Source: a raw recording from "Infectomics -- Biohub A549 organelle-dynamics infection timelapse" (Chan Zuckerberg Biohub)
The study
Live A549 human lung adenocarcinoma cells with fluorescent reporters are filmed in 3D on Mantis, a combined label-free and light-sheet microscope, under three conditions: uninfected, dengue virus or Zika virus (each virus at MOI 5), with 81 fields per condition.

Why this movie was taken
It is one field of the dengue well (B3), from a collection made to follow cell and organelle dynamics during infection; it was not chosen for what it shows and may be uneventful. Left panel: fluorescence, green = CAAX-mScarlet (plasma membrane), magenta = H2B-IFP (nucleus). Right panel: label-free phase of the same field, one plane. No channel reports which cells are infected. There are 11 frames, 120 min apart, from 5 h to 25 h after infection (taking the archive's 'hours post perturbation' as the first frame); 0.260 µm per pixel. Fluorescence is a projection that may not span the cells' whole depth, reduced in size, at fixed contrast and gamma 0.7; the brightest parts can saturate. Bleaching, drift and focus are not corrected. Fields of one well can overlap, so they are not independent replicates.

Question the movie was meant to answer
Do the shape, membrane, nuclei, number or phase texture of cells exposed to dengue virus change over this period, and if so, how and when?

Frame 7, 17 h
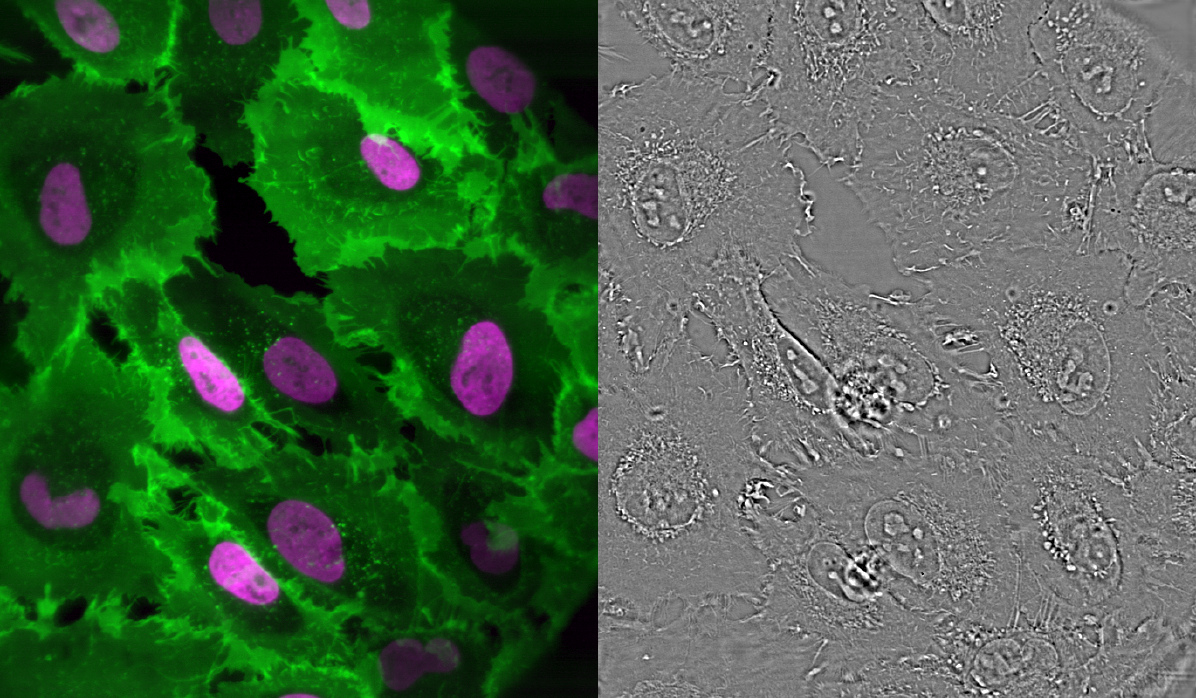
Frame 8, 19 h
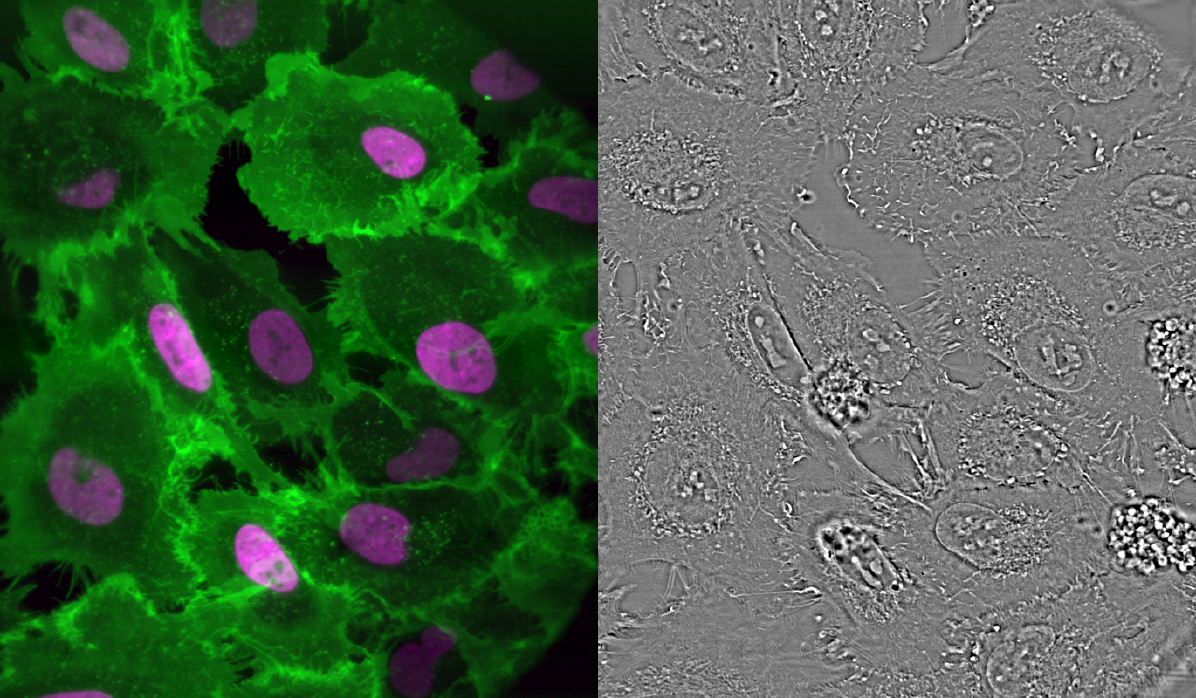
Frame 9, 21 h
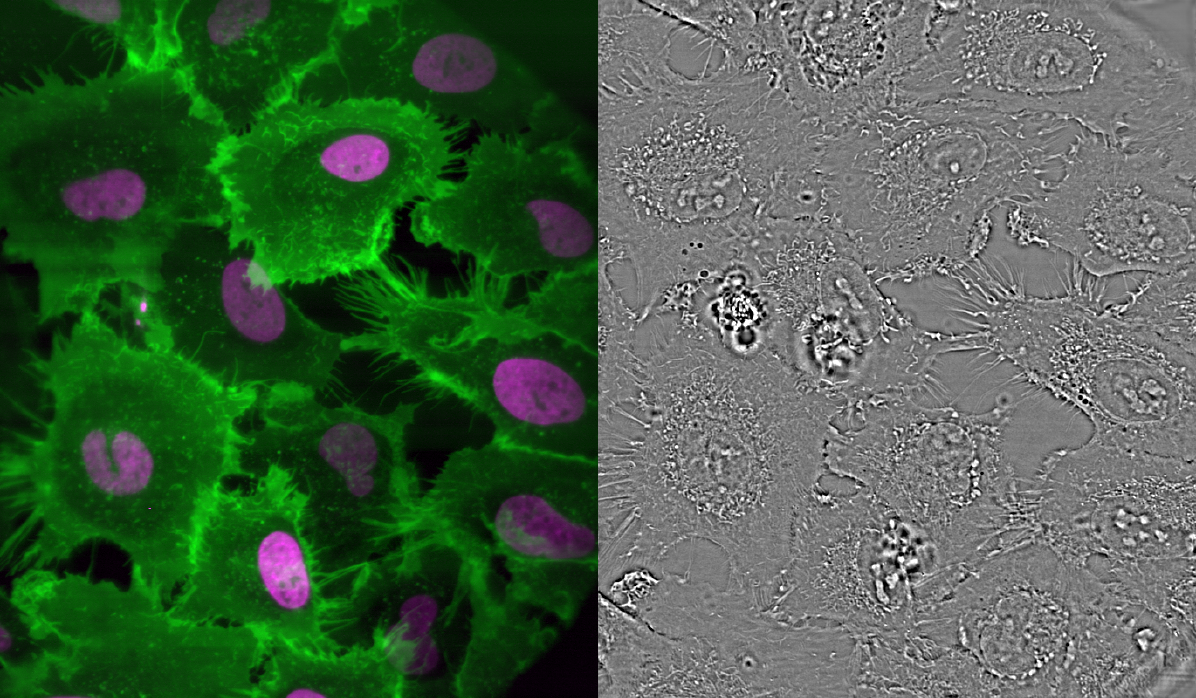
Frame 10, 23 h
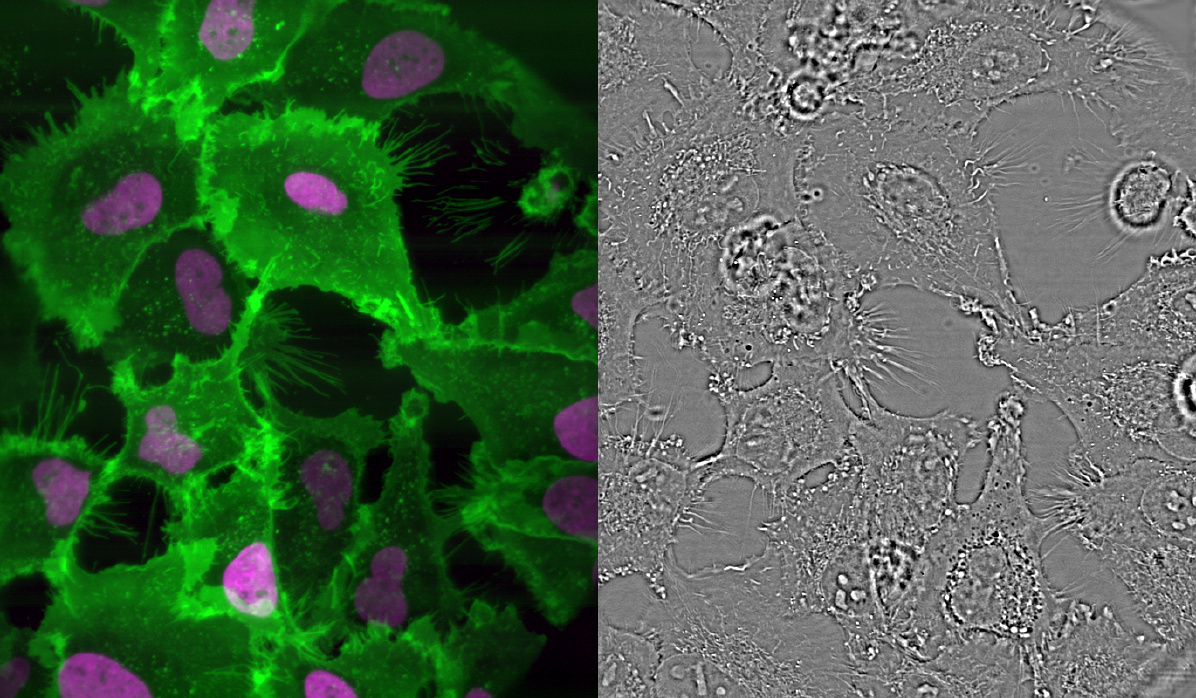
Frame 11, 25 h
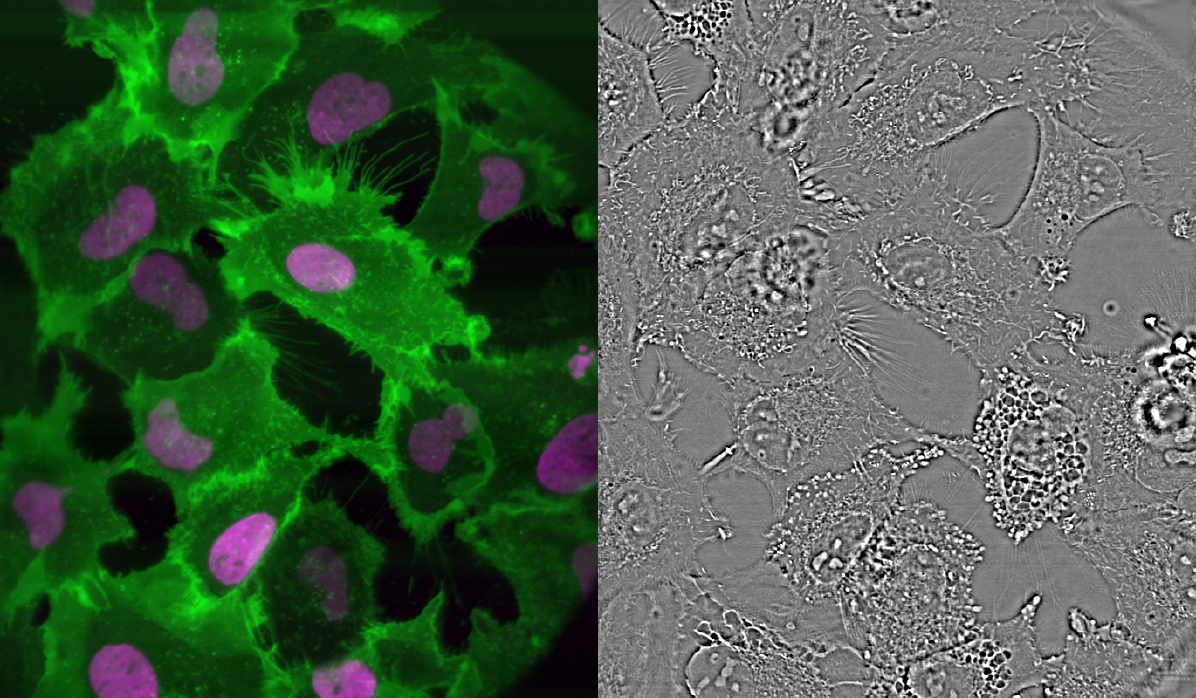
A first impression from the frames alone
Vesicles spread from a perinuclear ring to fill the cytoplasm of some cells within two hours. Frames: phase shows round vesicles around one nucleus at 23 h; at 25 h they pack that cell's cytoplasm and similar texture appears in a few others, while neighbours look ordinary. CAAX does not obviously outline each vesicle. Knowledge: dengue remodels ER membranes and alters lipid metabolism, but flavivirus replication vesicles are far below this optical scale. Inference: these are probably swollen ER or endosomes, lipid droplets or stress vacuoles. Per the notes, two other dengue fields held packed cells at 25 h and three uninfected fields did not, making this the best candidate well-level effect, although it is one well against one.

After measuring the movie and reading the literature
Some dengue-exposed cells fill with vacuoles by 25 hours
In three fields of one dengue well, about 6 of 51 human lung cells were packed with probably watery compartments about 1-4 µm wide at 25 hours, against 0 of 44 in two uninfected fields, but nothing in the film shows which cells were infected.

Untested first: no channel marks infection or organelle, and each condition is one well. The film can show what the cells do, not why.

By 25 h a few A549 cells in this dengue field have a cytoplasm filled with dark compartments sharing bright walls, around an intact nucleus, while most neighbours look ordinary. Counting by eye against segmented nuclei, 3 of 17 cells here, 2 of 22 in a second dengue field and 1 of 12 in a third were packed: 6 of 51, against 0 of 44 uninfected cells and 0 of 19 Zika-exposed cells. The counts were not blind.

Onset can be bracketed in four cells. In the second field two cells stay in place, look ordinary at 23 h and are packed or swollen at 25 h; an edge cell in the third does the same. Only the main movie's cell has a perinuclear vesicle ring first, so 'ring, then fill' is 1 of 4. Even that link is uncertain: two dim bilobed nuclei lie close together, and shortest distance would swap them, though lobe sizes, brightness and the leading process favour the reader's choice.

A compartment detector agrees: 42, 59 and 11 clustered hits in dengue at 25 h and 0, 0, 0 elsewhere. Across thresholds dengue gave 8-71 and the other fields 0-7. Looser clustering rules do not separate the wells, and some dengue hits come from debris.

Could the processing make this? Fluorescence projection cannot, because the compartments are in phase. Phase is one plane, so a change in cell height could exaggerate the change, and CAAX outlining could be lost in the projection. Sharp neighbours, stable sharpness and fixed contrast argue against a focus or display artefact.

Dark interiors beside bright nucleoli suggest watery vacuoles rather than lipid; this is inference, as phase sign is uncalibrated. Weak CAAX outlining leaves ER or endosome open. Infection is a plausible cause, about 55%; a well effect, about 30%, cannot be excluded because the control had no vehicle.

No paper accompanies the data. The nearest paper opened reports strong vacuolation from dilated ER in epithelial Caco-2 cells with tick-borne encephalitis virus at 24-72 h; dengue exposure vacuolates monocytes at 24 h, and Zika vacuolates myoblasts. What is left as new is live, label-free timing in dengue-exposed A549 cells. A mock well, replicate wells, dsRNA or NS3 staining with ER and LAMP1, and blind scoring of all fields would settle it.

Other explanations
1. Well-specific non-viral stress (inoculum components, osmotic change, light, plate position), about 30%. For: one dengue well, control received no vehicle, the increase falls in the last frame in all three fields. Against: a minority of cells respond; the other wells had the same imaging. The test needed, a mock-inoculated or replicate well, cannot be run here.
2. Cells dying for another reason, about 10%. For: debris and rounded cells in dengue fields. Against: packed cells remain attached with intact nuclei; fields of uninfected cells lack them. An uninfected cell at 21 h with a bright-beaded edge shows vesicle-like texture alone is not specific.
3. Lipid droplets, 5-10%. Against: dark polygonal interiors sharing thin walls. Phase sign uncalibrated, no lipid stain.
4. Single replication vesicles: excluded by scale (about 0.1 µm, established knowledge).
5. Focus, single plane or display, under 5%. Neighbours sharp, sharpness 0.45-0.46 throughout the main movie, contrast fixed by the archive. A change in the height of the cell relative to the one phase plane could exaggerate the ring-to-fill change.
6. Wrong cell linked in the main movie, about 15%: would remove the only ring-first case, not the vacuolation.
(Items 1, 2 and the dengue explanation address cause; items 3-5 what the compartments are.)

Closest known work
Nearest opened: PMC4018392 (passages): tick-borne encephalitis virus in Caco-2 epithelial cells, strong vacuolation at 24-72 h, rough ER dilating into large caverns. Same: flavivirus, human epithelial line, time, scale class. Differs: virus, cell, fixed cells, infection confirmed.
PMC8121593 (passages): dengue-exposed blood monocytes vacuolated at 24 h (82.5% against 24.1% mock), tied to TNF-alpha. Same: dengue, time. Differs: phagocytes, fixed stain, no productive release.
PMC7508361 (passages): Zika in human myoblasts, paraptosis-like vacuolation at 48 h; cites Monel et al. 2017 for massive vacuolation. Differs: virus, cell, fixed.
PMC6971992 (review, passages): describes Monel's time-lapse and EM evidence for ER-derived vacuoles in Zika-infected cells.
Monel et al. 2017, PMC5470047: not in the open collection; not read, so whether it also tested dengue is unknown to me.
PMC11496782 (opened): label-free live imaging of JEV-infected Vero cells; perinuclear convoluted membranes confirmed with NS3/KDEL; no packed vacuoles in the text read.
PMC5829438 (passages): dengue cytopathic effect in retinal epithelial cells by 48 h; word search found no vacuoles.
PMC9267113 (abstract only): drug-induced macropinosome-derived vacuolation in A549.
Left as new: only the live, label-free timing (2 h) in dengue-exposed A549 cells.

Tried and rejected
Centroid-distance tracking favours swapping the two bilobed nuclei; outweighed by lobe sizes, brightness and leading process, but it stands as contrary evidence. Phase-correlation drift test locked to a fixed pattern, uninformative. CAAX-to-phase correlation: null in one cell, weakly positive in the other, undecided. Unclustered and loosely clustered counts do not separate wells (uninfected 003000 rises), so not used as support. An earlier idea of an excess over Zika is dropped. Eye counts were not blind. Third uninfected field and two dengue fields not opened (limit of five).

